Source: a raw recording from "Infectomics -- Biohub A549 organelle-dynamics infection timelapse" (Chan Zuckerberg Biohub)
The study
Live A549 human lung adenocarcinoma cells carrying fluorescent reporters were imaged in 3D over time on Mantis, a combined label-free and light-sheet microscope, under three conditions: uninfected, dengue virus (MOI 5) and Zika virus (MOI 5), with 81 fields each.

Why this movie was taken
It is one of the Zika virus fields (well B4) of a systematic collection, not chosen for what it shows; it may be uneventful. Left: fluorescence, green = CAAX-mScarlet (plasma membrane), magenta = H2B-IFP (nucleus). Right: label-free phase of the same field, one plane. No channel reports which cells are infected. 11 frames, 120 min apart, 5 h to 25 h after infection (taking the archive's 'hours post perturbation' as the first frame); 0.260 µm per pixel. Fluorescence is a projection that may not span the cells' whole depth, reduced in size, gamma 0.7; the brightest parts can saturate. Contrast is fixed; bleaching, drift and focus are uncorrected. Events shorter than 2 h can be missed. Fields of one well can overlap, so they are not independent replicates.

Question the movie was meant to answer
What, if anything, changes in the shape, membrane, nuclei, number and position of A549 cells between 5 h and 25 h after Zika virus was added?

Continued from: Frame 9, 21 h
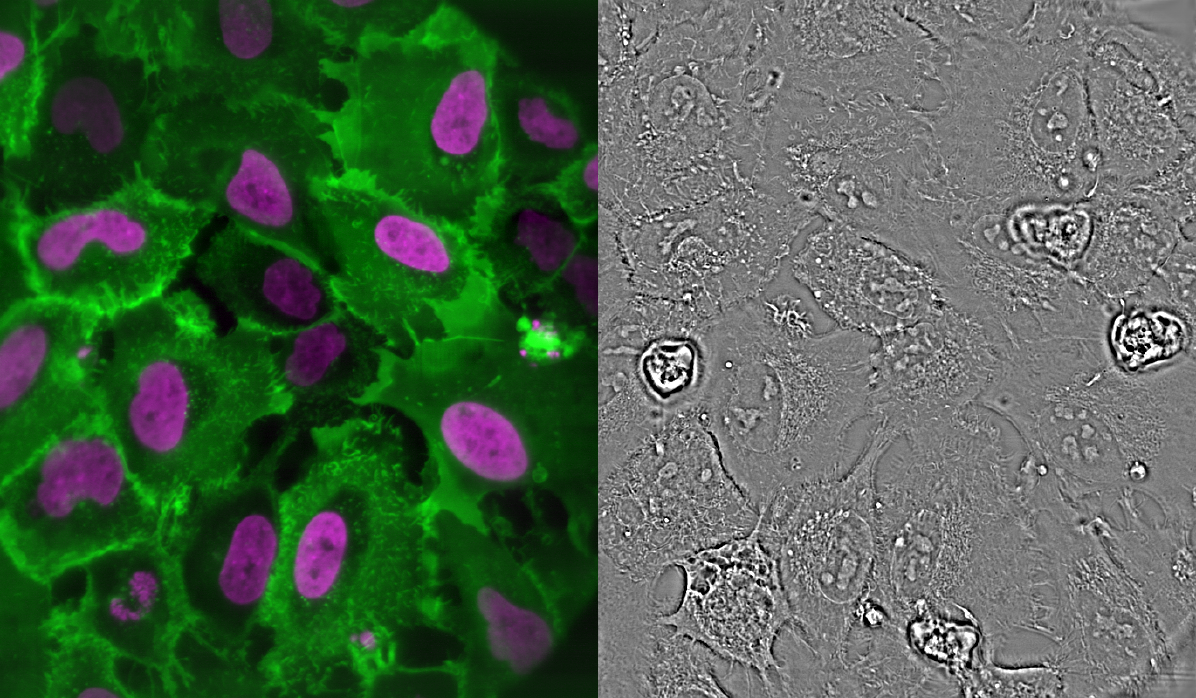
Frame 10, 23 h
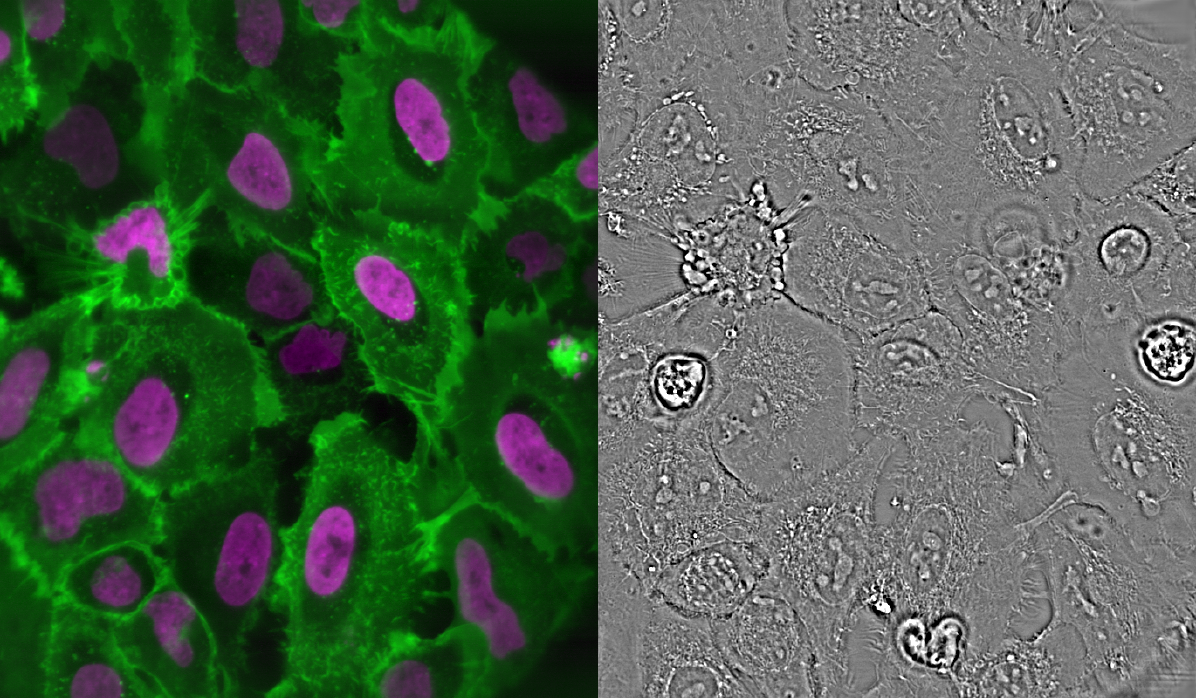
The lower-left cell has probably divided. Two small, compact nuclei lie where its clumped H2B was, each in a cell outlined by CAAX, and together they carry about as much H2B signal as the single nucleus did at 17 h. The clumps were then mitotic chromosomes and the spikes retraction fibres, although two neighbours moving in remains possible.

The upper-left cell has meanwhile drawn its spread body into a compact mass with radiating membrane fibres. Its bent nucleus, followed since 15 h, is now a brighter H2B horseshoe around a CAAX-positive zone, smaller but with little change in total signal, so its chromatin has been concentrated rather than lost. Actomyosin contraction has probably pulled the cell in. The beaded, bubbly surface suggests early death, but the lower-left cell looked similar before its probable division, and prometaphase chromosomes can form such a horseshoe.

Beside the apoptotic remnant, a dim nucleus is notched where phase shows a sharp-rimmed sphere. This resembles the dim nucleus at 17 h, so a bulging or tilted nucleus partly missed by the projection is more likely than a vacuole. One of the two central dim nuclei has become angular and lobed. Infection, squeezing or stress could each explain these changes.

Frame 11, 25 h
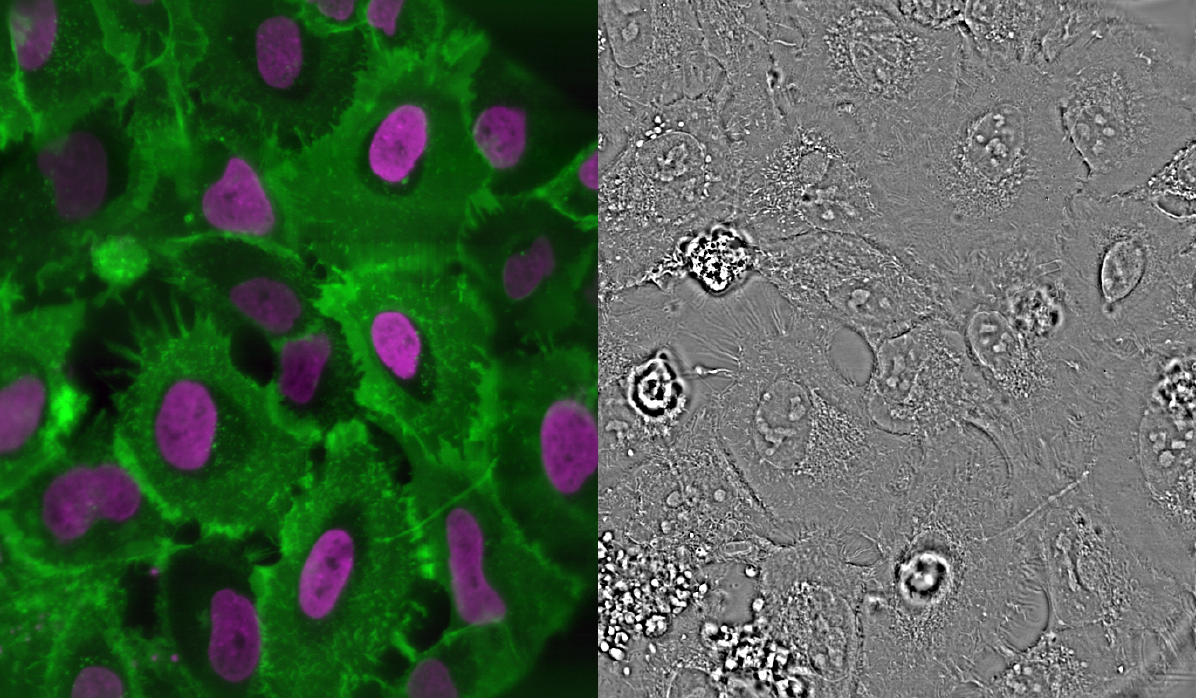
Cell death has probably spread on the left side of the sheet. The upper-left cell has collapsed from its fibre-anchored, horseshoe-nucleus form into a small, blistered, CAAX-positive ball with no clear H2B. That favours apoptosis over my prometaphase alternative, though its chromatin could lie outside the projected depth.

Both compact lower-left nuclei are gone too. Two clusters of refractile beads occupy that area, with only scattered H2B specks, so both cells probably fragmented. They may be sister cells that died within about 2 h of dividing, which would suggest that the mother entered mitosis already damaged.

Survivors are adjusting to the losses: the large cell beside the collapsed one has shifted about 10 µm away, leaving fibres stretched across newly bare substrate. The notched nucleus on the right is now outlined by H2B as a narrow, smooth oval, so that indentation also reversed, though phase still shows its sharp rim.

Over 20 h, then, migration and nuclear shape changes continue while deaths gather late. Two other fields of this Zika well also gain refractile dead bodies late, and three uninfected fields do not, which supports a Zika contribution. With one well compared on each side and no infection marker, the cause of any single death stays open.

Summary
A549 cells form a loose, motile sheet: lamellae and contraction move them, while adhesions and cell contacts hold them. At 5 h they bordered open substrate with interphase nuclei; one H2B-bearing fragment shows that some death came earlier. From 7 to 13 h, spreading and inward migration largely closed the gap. Visible nuclei rose from about 15 to just over 20 by 15 h, before any probable division, so mainly by migration into the field; the count then stayed roughly level. Several nuclei notched or bent. Two (13 and 17 h) lost much of their projected H2B under a sharp phase rim and recovered within 2 h, probably by bulging or tilting rather than condensing.

Rounded or beaded remnants of whole cells appeared from 15 to 17 h. The right-hand cell probably became apoptotic by 19 h, with scattered H2B beads at 21 h. The dim-nucleus cell had probably divided by 21 h. On the left, a vacuole-rich cell probably entered mitosis at 21 h and gave two compact nuclei at 23 h, replaced by beads and H2B specks at 25 h. The horseshoe-nucleus cell collapsed into a blistered ball. Survivors remained spread and motile.

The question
The movie answers the question partly. It clearly shows cells changing shape and position and the gap filling (5, 11 and 15 h), and nuclei changing outline (11, 15 and 21 h). CAAX redistributed among folds, lamellae and contacts, but no sheet-wide membrane change is evident. Probable deaths gather late: the fragmented right-hand cell (21 h), then the blistered and beaded cells on the left (25 h). Most cells still look intact at 25 h, and nuclear number does not clearly fall, though migration could mask losses.

Comparison helps. Three uninfected fields show the same crawling, gap filling, nuclear notching and, in one cell, the same rimmed nucleus with missing H2B that later recovered, so these are not signs of infection. Highly refractile area, a rough index of dead bodies and vacuolated cells, rose about 2.4- to 3.7-fold from 5 to 25 h in this and two other Zika fields, but changed by no more than about a quarter in the uninfected ones. Late death is therefore probably enriched in the Zika well. One well on each side cannot separate virus from well-to-well differences, and no marker links a dying cell to infection. Elsewhere, wild-type A549 cultures showed no visible loss six days after low-dose Zika (PMC7349056), so such death is not inevitable.

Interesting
1. *Recurrent nuclear notching.* Some nuclei curve around granular or CAAX-positive zones; the upper-left one persisted and deepened before its cell collapsed, while others reversed. Viral membranes, Golgi or cytoskeletal pressure could indent them, and uninfected nuclei notch too. I am confident of the shapes, not the cause. Test: stain the same cells for Zika NS3 or dsRNA, ER, Golgi and lamin, against uninfected controls.

2. *Mitosis followed by death in a vacuole-rich cell.* The two lower-left nuclei at 23 h together carry about as much H2B as the mother did at 17 h, which fits division, yet both were gone 2 h later. Zika disturbs mitosis in neural progenitors (PMC5180086) and can cause paraptosis-like vacuolation (PMC6971992); cells with large vacuoles around the nucleus also appear in another field of this well from 19 h, and none was seen in the uninfected fields. Confidence is moderate for division and low for cause. Test: image every 5–10 minutes with ER, caspase-3/7 and infection reporters, adding caspase inhibitors.

3. *Remnants against living cells.* At 25 h, refractile bodies overlie or adjoin cells with intact nuclei, one near the bottom centre and one at the right edge. Neighbours may be engulfing dead cells, possibly with viral material, but settling on top is equally possible. Test: examine the 3D stack and use a pH-sensitive label for dead-cell cargo.

